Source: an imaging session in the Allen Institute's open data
# A rewarded motor cortex neuron changes when it bursts, without bursting more

For fifteen minutes, one neuron in a mouse's motor cortex controlled the animal's water supply. The usual result of this arrangement is that the neuron becomes more active. This one did not. It was already the busiest cell body in view, and it burst no more often in the task than it had at rest. Its resting activity alone would have won about as many trials as the mouse really won.

What changed was its timing. At first the neuron ignored the start of a trial. By the last third of the session it burst within a second of the start on more than half the trials. After a reward it usually paused for about three seconds, and many of its neighbours stayed quiet until the next trial. The task seems to have imposed a schedule on activity that the cell was producing anyway.

## The circuit and the task

Layer 2/3 of motor cortex is a network of excitatory pyramidal neurons held in check by local inhibitory cells. It combines input from sensory cortex, frontal cortex and thalamus, and drives the deeper neurons that send commands out of the cortex. In ordinary learning, nobody knows which of these cells are responsible for success. A brain-computer interface settles the matter by making reward depend on one chosen cell, the conditioned neuron. In the published form of this task, that cell is picked for being active but barely responsive to trial start (Daie and colleagues, 2026, bioRxiv preprint), so both traits were probably there by design.

The mouse was a head-fixed, four-month-old female whose excitatory neurons made the calcium indicator jGCaMP8s, which brightens when a cell fires. A two-photon microscope imaged one plane of primary motor cortex, 155 micrometres deep, 58 times a second. Each trial began with a water spout out of reach and a tone. Brightening of the conditioned neuron drove the spout towards the mouth. If it arrived within ten seconds, a lick released water, and the next trial waited until the neuron had fallen quiet. There were 87 trials, with three to four minutes of rest recorded before and after. The experimenter made the task harder twice, cutting the spout's sensitivity to 58% of its starting value near trial 42 and to 41% near trial 70. Cells were also stimulated with light before the first rest and after the second, in blocks not examined here.

Besides the conditioned neuron, 158 cell bodies were identified. Responses to the task are described for 137 sources with clear calcium signals, called active cells here. Of these, 56 are among the identified cell bodies, and the others may include dendrites or axons. Their responses are given in SD units, meaning multiples of each cell's standard deviation during the task. Early, middle and late mean thirds of the trials.

## A habitual burster among quiet neighbours

Strong firing was rare in most of this circuit. During the task the median cell body produced 0.9 large calcium transients a minute, and 84 of the 158 produced fewer than one. The busiest tenth supplied 41% of all transients. Single spikes probably went undetected, and dim cells yielded fewer transients than bright ones, so these figures understate firing.

The conditioned neuron, one of the brightest cells, stood at the far end of this range. No other cell body produced as many large transients in either rest period, and only two did in the task. Its signal rose in abrupt steps, typically by 136% of its baseline brightness in under a fifth of a second. Steps this large almost certainly reflect several spikes, and are called bursts here. They came in runs: about half followed the previous burst within 1.5 seconds. Three other structures, probably its own dendrites, brightened at the same moments.

Each burst also lingered, taking about 0.46 seconds to fall by half, against 0.21 seconds in other active cell bodies. Longer spike trains or a heavier load of indicator could explain this. Either way, a large and lasting signal made the task nearly all-or-none. One or two bursts sufficed on 56 of the 72 rewarded trials, and the spout typically arrived 0.8 seconds after the first burst that followed the tone. Of the 15 missed trials, nine contained no burst and six contained only one.

## The neuron won without firing more

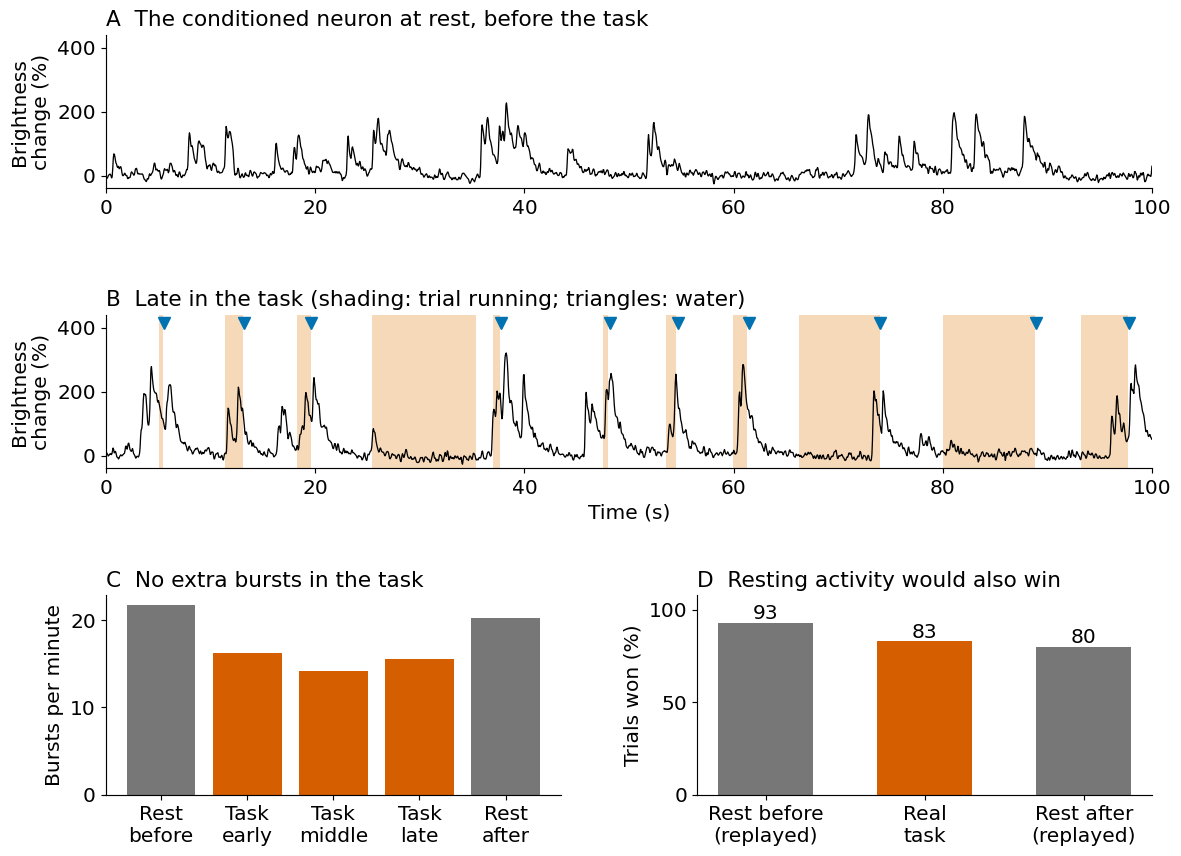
The neuron burst 21.8 times a minute at rest before the task, 15.4 times a minute during it, and 20.2 times a minute afterwards (panels A to C), though the rests were too short to establish a real dip. Bursts were somewhat larger in the task than beforehand, 136% against 106%, so its average brightness above baseline came out almost the same, 35% against 34%. Neither the rate nor the size of bursts grew as the task went on. The mouse won exactly 24 of 29 trials in each third.

A simple model of the spout, fitted to reproduce the outcome of 85 of the 87 real trials, shows how little was being asked. Driven by the neuron's resting activity from before the task, it wins 93% of trials. Driven by the resting activity from afterwards, it wins 80%. The real figure was 83% (panel D). These estimates are rough, but the success rate gives no evidence of learned control.

This differs from the average result for the task. Daie and colleagues found that conditioned neurons increased their activity 2.2-fold over 40 trials, and that success rates rose with it. The likely reason for the difference is that this cell's ordinary output already met the demand. If learning strengthens whatever distinguishes rewarded trials from failures, there was little pressure to fire more. There was still something to gain by firing sooner.

## Bursts moved to the start of the trial

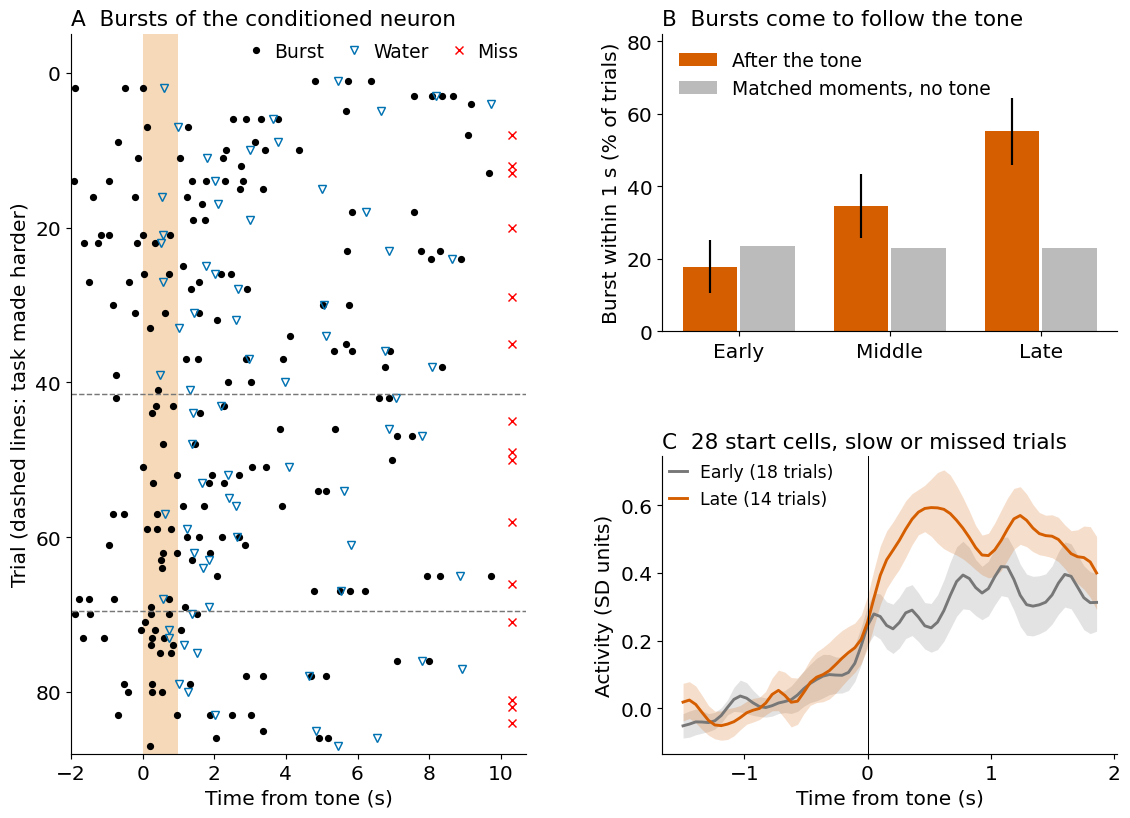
The neuron burst within one second of the tone on 5 of 28 early trials, 10 of 29 middle trials and 16 of 29 late trials (panels A and B). Its rate in that second rose from 13 to 50 bursts a minute while its overall rate stayed flat. On late trials with a prompt burst, the typical delay was about a quarter of a second. The spout withdrew just before the tone, so either event could have been the trigger.

The rules of the task could create a false impression of timing. Most trials start after the neuron has been quiet, when another burst might be due anyway. But at other moments with a matching history of silence, a burst followed within a second only 23% of the time, in every third of the session. Early trials, at 18%, were no different from this. Late trials, at 55%, were far above it (p < 0.001). Nor were these bursts just a rebound at a fixed delay after water. In the second half of the session they followed the tone whether the last reward had been recent (11 of 24 trials) or more than six seconds earlier (11 of 20).

The change was narrow and uneven. The upward trend across trials holds for the first second (p = 0.006, or 0.02 allowing for the choice of window), but not when bursts are counted over two seconds. Half of the late trials with a prompt burst came in one streak, trials 68 to 75, and only four of the last twelve trials had one. The benefit is also uncertain. The median time to bring in the spout fell from 2.7 to 1.7 seconds despite the harder settings, but slow trials and misses persisted, and that improvement is not statistically reliable.

A plausible mechanism is a brief input at trial start that became more effective at tipping an excitable cell into a burst. The shift became apparent around the first increase in difficulty. One session cannot show whether that increase caused it, or whether reward was needed at all.

## The start signal grew in the surrounding circuit too

The conditioned neuron was not alone in changing. Of the 137 active cells, 28 were excited at trial start and 12 were suppressed. The response of the 28 start cells grew from 0.30 SD units early to 0.52 late (p = 0.001). The neuropil, the mesh of axons and dendrites between cell bodies, brightened at trial start by 3.4% early and 6.5% late, although it rose to much the same level from a dimmer starting point. Measured by the growth of its fluorescence response, the conditioned neuron was outdone by 29 other cells.

Faster trials bring spout movement and licking closer to the tone, which could mimic a stronger start response. Yet the growth was just as large on trials where the spout took over two seconds or never arrived, from 0.31 to 0.51 (panel C above; p = 0.03). Three observations limit the result. Over half of the growth came after trial 67, when the image shifted slightly, perhaps with a change of posture. Up to half came from start cells becoming quieter before the tone. And across all active cells, large transients in the first second became no more frequent. The circuit drew a sharper contrast between the interval and the trial, without producing much more strong firing.

A shared input that strengthened over the session would account for both the neighbours and the conditioned neuron. It might carry expectation, arousal or a movement that the mouse came to make at the tone. Daie and colleagues found that learning this task alters local connections, especially those of cells active before the trial begins, so local change is also possible. This recording cannot separate the two.

## The neighbours did not forecast the bursts

If a broad local assembly drove the conditioned neuron, its activity should build before each burst. No such build-up was visible. For 41 runs of bursts that began well into a trial, the other cells' activity in the preceding half second gave no warning. On held-out trials it scored 0.45 at telling these moments from ordinary waiting, on a scale where 0.5 is chance and 1 is perfect. Between 0.5 and 1.2 seconds after the burst, when the spout was moving and licking often began, the same cells scored 0.75. They registered the consequences of a burst far better than its approach.

The start cells were little better as predictors. Once the trend across the session is allowed for, the size of their response did not reliably tell whether the conditioned neuron would burst promptly. They responded as strongly on missed trials as on rewarded ones, 0.46 against 0.42 SD units. Misses were therefore not trials whose start the cortex failed to register.

The decisive input probably came from outside this thin plane, or from a few cells, or too quickly for calcium signals to reveal. A body movement remains a plausible source. In rat motor cortex, the neurons most closely tied to movement are weakly tied to their neighbours (Kells and colleagues, 2019, Nature Communications).

## Cells that had been waiting fell quiet when water came

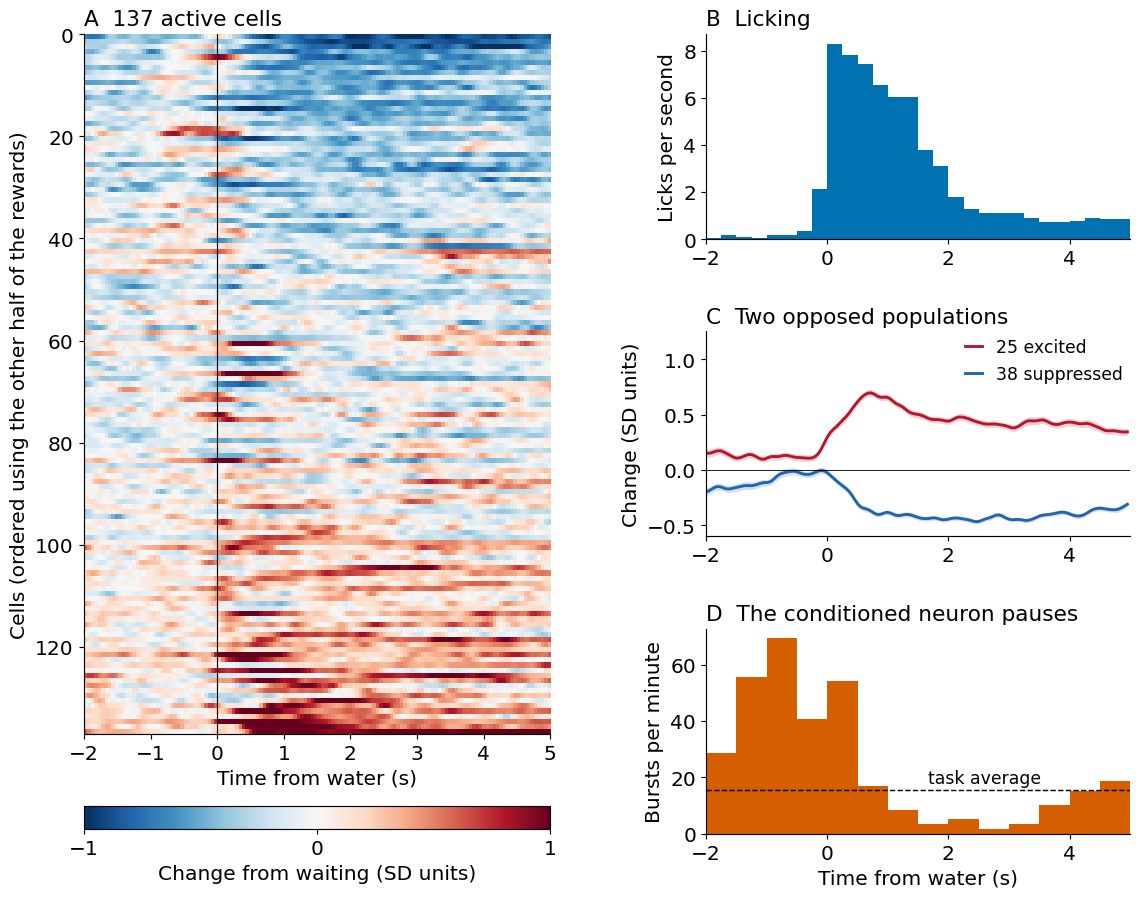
Reward divided the circuit. One to three seconds after water, 38 active cells (28%) were less active than while the mouse waited for the spout, and 25 (18%) were more active (panels A and C). Each cell's response was consistent between alternate trials (correlation 0.84 across cells). Suppressed cells, picked on half the trials and measured on the others, dropped from about 6 large transients a minute to 1.3. The neuropil dimmed by 6%, reaching its lowest point two seconds after water. Start cells fell mostly on one side of this divide: 15 of the 28 were suppressed, and only one was excited.

The conditioned neuron finished its run of bursts in the first half second and then paused (panel D). Between one and four seconds after water it produced 18 bursts in the whole session, where its behaviour at other times predicts 65. This was not simple exhaustion. That prediction allows for how recently it had burst, and at rest it kept bursting about 26 times a minute in the equivalent seconds after a run began. Outside the pause its task rate was 19 a minute, so the pause explains much of the shortfall from rest.

Licking can shift the brain and dim the image, and some of the effect may be of this kind. Among patches without clear calcium signals, 11% also appeared suppressed and 9% excited. The balance of suppressed and excited cells also depends on how much background glow is discounted, and becomes roughly even under a severe correction. But discrete transients across all 158 cell bodies fell by a third, and the suppression far outlasted rapid licking, which ended by two seconds (panel B). When the next trial was slow to come, about two thirds of the suppression remained five to seven seconds after water.

The circuit thus alternated between a waiting state, switched on at the tone, and a between-trial state that began with drinking, each with its own cells. Water, licking and the end of the trial came together, so any of them could have thrown the switch. The excited cells might recruit inhibitory neurons that silence the others. Alternatively, the input that sustains waiting might simply stop. Inhibitory cells were not labelled, so both remain guesses.

## Two small groups changed within minutes

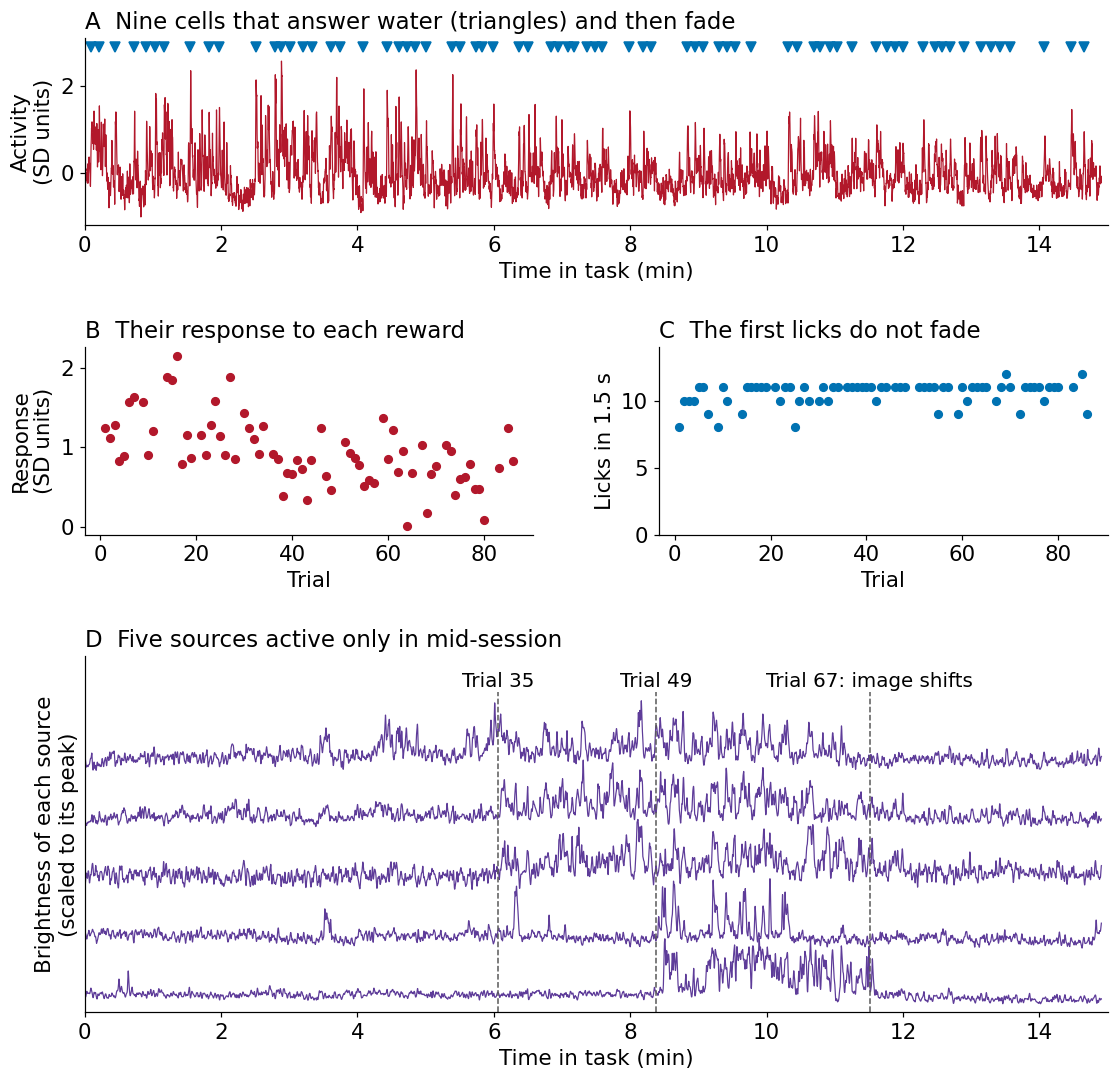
The active cells were largely independent. The average correlation between pairs was 0.01, and the strongest shared pattern held 5% of the variance, against 2% by chance. Against this background stood six groups of five to nine cells, with internal correlations near 0.2. Chance never produced a group larger than three.

One group of nine answered water, and its response halved from about 1.4 SD units early to 0.7 late, mostly within the first six minutes (panels A and B). The mouse typically made ten or eleven licks in the same 1.5 seconds throughout (panel C), although later, trailing licks became fewer. The group's baseline brightness fell by only about 8%, and the suppressed cells kept their response to water unchanged. These nine cells therefore did not simply count licks. They may have followed the novelty or value of the water, or the force of licking. The fading was not universal: among all 25 water-excited cells, six weakened reliably and two strengthened.

A second group, of five, was active mainly in the middle of the session (panel D). Three members were busy by trial 35, and two more joined abruptly at trial 49. In the next two minutes they averaged 17 large transients a minute, against 2 at other times. The conditioned neuron carried on at its usual rate. All five were nearly silent once the image shifted at trial 67. None is a confirmed cell body, and fine branches can pass in and out of focus, so a change of posture or focus would fit as well as a change in firing.

The wider pattern of which cells fluctuated together also moved. Its similarity to the first quarter of the task fell from 0.46 in the second quarter to 0.24 in the last. The two rest periods resembled each other (0.29) more than either resembled the task (0.08 and 0.13). But the image followed the same course: even inactive patches changed brightness when the task began and partly changed back when it ended. These differences therefore cannot be taken as cells changing partners.

## What one session can show

These results come from one conditioned neuron in one mouse, whose earlier training is not known. Licks were the only movements examined, so posture, whisking and arousal could contribute to any of the changes. The image shift around trial 67, seen even in inactive patches, may mean a small change of focus. The conditioned neuron's baseline was steady across the task, and its new timing had begun to appear before that point, on 11 of the preceding 25 trials. The fading of the water group also came earlier, as did part of the growth of the start response.

Within those limits, the session separates three things that are easily treated as one: earning rewards, firing more and firing at the right time. This neuron earned rewards from the first trial and never raised its burst rate. Over fifteen minutes it became more likely to fire at the start of the trial, as the circuit around it marked that moment more sharply.

